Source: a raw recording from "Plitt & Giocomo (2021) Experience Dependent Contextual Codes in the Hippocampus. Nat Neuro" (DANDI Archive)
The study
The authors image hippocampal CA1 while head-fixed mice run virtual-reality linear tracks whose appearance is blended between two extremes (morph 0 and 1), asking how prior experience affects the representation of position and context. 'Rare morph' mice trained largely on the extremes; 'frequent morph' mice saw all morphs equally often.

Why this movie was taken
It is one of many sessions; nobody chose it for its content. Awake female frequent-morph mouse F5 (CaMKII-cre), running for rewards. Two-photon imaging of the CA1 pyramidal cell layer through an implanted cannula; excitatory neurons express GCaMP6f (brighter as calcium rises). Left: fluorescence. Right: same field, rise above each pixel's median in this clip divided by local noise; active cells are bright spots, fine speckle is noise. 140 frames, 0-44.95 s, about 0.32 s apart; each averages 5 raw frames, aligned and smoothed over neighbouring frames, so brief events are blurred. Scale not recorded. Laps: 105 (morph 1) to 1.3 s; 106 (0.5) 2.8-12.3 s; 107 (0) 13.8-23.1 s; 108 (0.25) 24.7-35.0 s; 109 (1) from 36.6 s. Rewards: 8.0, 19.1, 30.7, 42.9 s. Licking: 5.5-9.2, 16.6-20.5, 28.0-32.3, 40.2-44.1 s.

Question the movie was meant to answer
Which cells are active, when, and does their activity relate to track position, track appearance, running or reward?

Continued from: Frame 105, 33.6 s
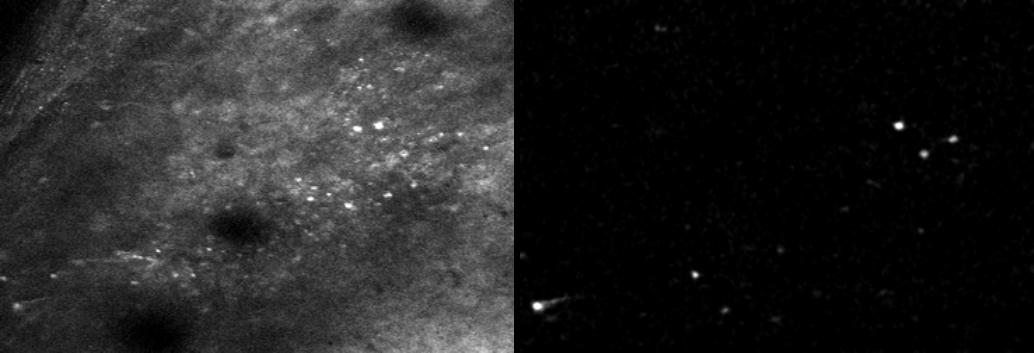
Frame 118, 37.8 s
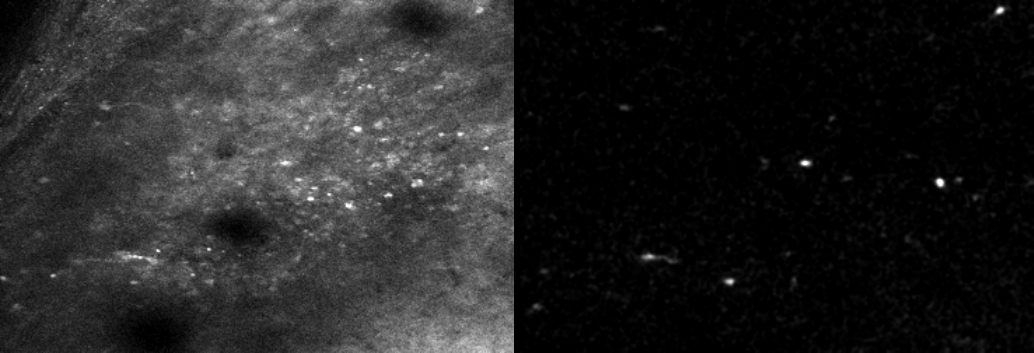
CA1 finishes lap 108, spans the gap with essentially one strongly active neuron, and starts lap 109 (morph 1) with a scattered new set. The three dense-patch cells drop sharply by 34.3 s, as expected once their bursts end, while the edge cell loses most of its process but keeps a bright soma. That soma fades gradually and is weak by 36.5 s, too slowly for a single burst, so it probably kept spiking. Several process-bearing cells far from the patch brighten briefly at 34.3-34.9 s. One is the neuron that lit at reward on laps 106 and 107. It stayed dark at this lap's reward and fires now near 430 cm with no water, so it is not a simple reward cell.

One cell rises by 34.9 s, dominates at 35.6 s and is faint by 36.5 s. Smoothing prevents separating a track-end field from a response to the track vanishing at 35.0 s.

After onset at 36.6 s, an elongated cell is bright by 37.2 s, joined by four separated cells by 37.8 s. One of the four, with a lit process, also fired early on laps 107 and 108 but not 106, making it a candidate early-track cell at morphs 0, 0.25 and 1. The dense-patch start cells of laps 106 and 108 stay dark, although running is similarly fast (about 72 cm/s); remapping or lap-to-lap variability fits better.

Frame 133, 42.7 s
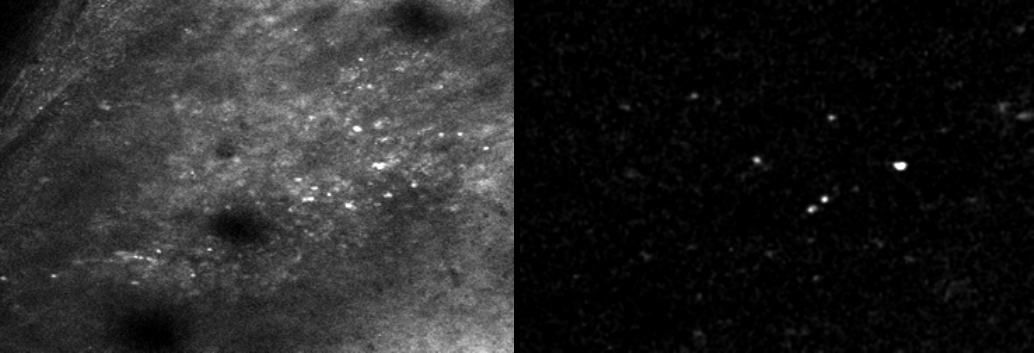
CA1 drops its start-of-lap cells on lap 109 (morph 1), runs through a sparse mid-lap phase, then recruits neurons one after another toward reward. The elongated dense-patch cell and the edge cell are nearly dark by 38.8 s, and a third is dim, as expected once bursts end. The cell with the lit process stays strong to 40.1 s and is weak by 41.1 s, too long for a single burst. Lap 108 had a similar mid-lap lull, but the persistent process then belonged to a neighbouring neuron that stays almost dark now.

One cell strengthens by 40.1 s, just before licking begins. By 41.1 s three others are clear, and the strongest is faint by 42.0 s. That cell also fired at about 265 cm on lap 107 (morph 0), the same stretch as now, whereas it was silent before reward on laps 106 and 108. Conversely, of the two cells that fired strongly before reward on those laps, one is silent here and the other only weak. A dense-patch cell then rises and is joined by an immediate neighbour at 42.7 s, while another cell surges from faint to dominant within 0.7 s. Water arrives only at 42.9 s, so it triggered none of this. Staggered peaks during licking again favour successive place fields over one lick signal, with which cells take part differing from lap to lap.

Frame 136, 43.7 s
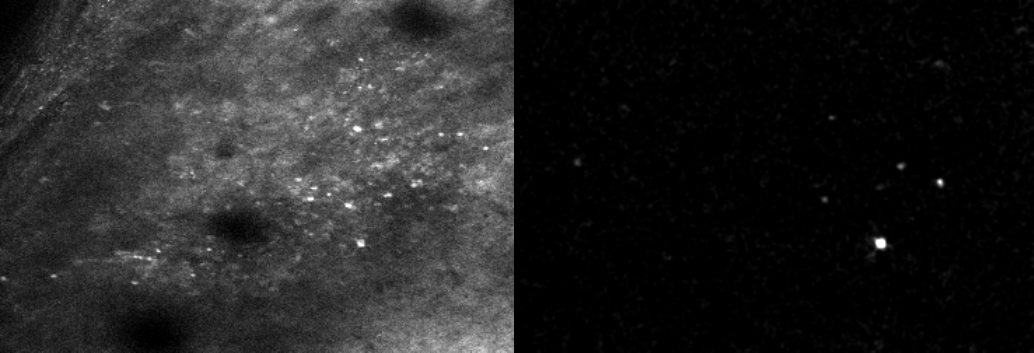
CA1 quiets its pre-reward group around reward on lap 109, while one neuron fires a strong burst at almost the moment water arrives (42.9 s). The group shuts down in sequence: one cell is already fading at 43.0 s, the lower of the two dense-patch neighbours is nearly gone by 43.3 s, and its partner and the previously dominant cell dim only by 43.7 s, as GCaMP6f releases calcium. Licking continues throughout, so again it does not sustain them.

The bursting cell, at most faint at 42.7 s, is bright by 43.0 s and fills radiating processes, probably dendrites, by 43.3 s. These dim by 43.7 s while its soma stays intense. Frame smoothing cannot tell whether its spikes preceded the water, so reward, position and anticipation all remain possible. It is not the cell that burst with similar radiating processes before reward on lap 108, and it was not active at the earlier rewards, so a general response to water is unlikely.

Another cell rises from 43.3 s, after the water, but it is one of the cells that fired at the start of this same lap. It has two firing episodes at distant positions and is not specific to reward.

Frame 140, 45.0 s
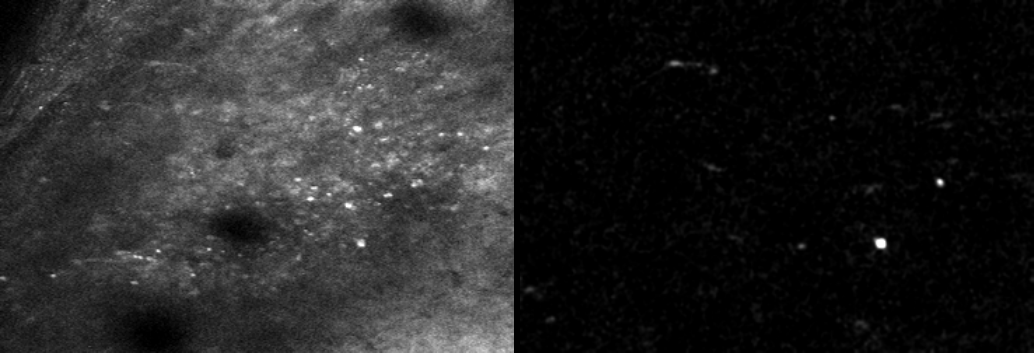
CA1 settles into a post-reward quiet on lap 109, as on laps 106 and 108, with only two somata still strongly active when the clip ends. The remaining weaker cells fade by 44.3 s as GCaMP6f releases calcium. The bursting cell has lost its radiating processes but keeps an intense soma to 45.0 s, about 2 s after water; this probably needs continued spiking, though so large a signal also decays from view slowly. The second cell dips at 44.0 s and recovers by 44.6 s, suggesting renewed spikes.

A long process far from the dense patch emerges at 44.3 s and is clear by 44.6 s, just after licking ends at 44.1 s. It could be a dendrite filling with calcium, but several faint streaks appear elsewhere at the same time, so a small tissue shift as the mouse stops drinking is equally plausible. Post-reward recruitment on earlier laps came at a similar delay, but the clip ends too early to show whether it follows under morph 1.

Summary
CA1 pyramidal neurons fire sparsely, and GCaMP6f turns each burst into a brightening that outlasts the spikes by several hundred milliseconds. Throughout the clip, small, changing sets of cells took turns while most stayed quiet (about ten were active at 0.0 s). Mostly different cells spanned the gaps between laps (1.9, 12.6, 23.3-24.6, 34.9-35.6 s). Four-cell dense-patch groups opened laps 106 and 108 (2.9-3.6, 25.2-25.9 s) but shared only one cell; laps 107 and 109 began with scattered cells. Cells joined in a staggered series before each reward (6-8, 16.5-19, 28.5-30.7, 40-42.9 s) as the mouse slowed and licked, most strongly on laps 106 and 108. Activity then dropped on laps 106, 108 and 109; on lap 107 it rose briefly at reward and only returned to its earlier level. On the three laps followed further, other cells, different each time, brightened about 1.5-2 s after reward as running resumed (10.0, 21.3, 32.3 s). The clip ended with two strong somata.

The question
The movie answers partly. It shows clearly which cells are active and when. Two cells fired strongly before reward at nearly the same positions on laps 106 and 108 (morphs 0.5 and 0.25; 6-8 and 28.5-31 s), yet one was silent on laps 107 and 109 (morphs 0 and 1) and the other silent, then weak. A third fired near 265 cm on laps 107 and 109 only (18.4, 41.1 s), and a fourth early on laps 107, 108 and 109 (15.8, 25.5, 37.5-41 s). Every lap had slowing, licking and reward, so these alone do not drive such cells; place fields that depend on appearance, or vary between laps, fit better. One cell lit within 0.3 s of reward on laps 106 and 107 (8.4, 19.4 s) but not 108 or 109, and fired without water at 34.6 s, so it is not a pure reward cell. Each morph had at most one complete lap, so context and lap-to-lap variability stay inseparable; speed is logged only as 2 s means, and slowing, position and reward coincide.

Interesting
1. Pre-reward activity falls around water delivery on three of four laps, and different cells follow about 1.5-2 s later as the mouse speeds up. In another session of this mouse, activity also surged and fell during slowing and licking on a lap with no recorded reward, so water is not needed. I am fairly sure of this, less of the cause. Test: align traces to fine-grained speed, and omit or move rewards.

2. Lit processes fade before their somata (22.0-22.6, 25.5-26.8, 43.3-45.0 s). This holds when each is scaled to its own peak: at 22.6 s one unsaturated soma kept about 80% of its rise and its process about half. Dim signal sinking into noise is therefore not the whole explanation; faster clearance in thin dendrites is likely but unproven. Test: faster imaging of sparsely labelled cells.

3. Several somata stay bright in raw fluorescence yet are dark in the activity map (compare 0.0, 25.2 and 45.0 s). They may hold excess indicator, perhaps in the nucleus, or have high resting calcium, and may respond abnormally. The observation is firm, the cause a guess. Test: a static co-label, nuclear imaging and histology.

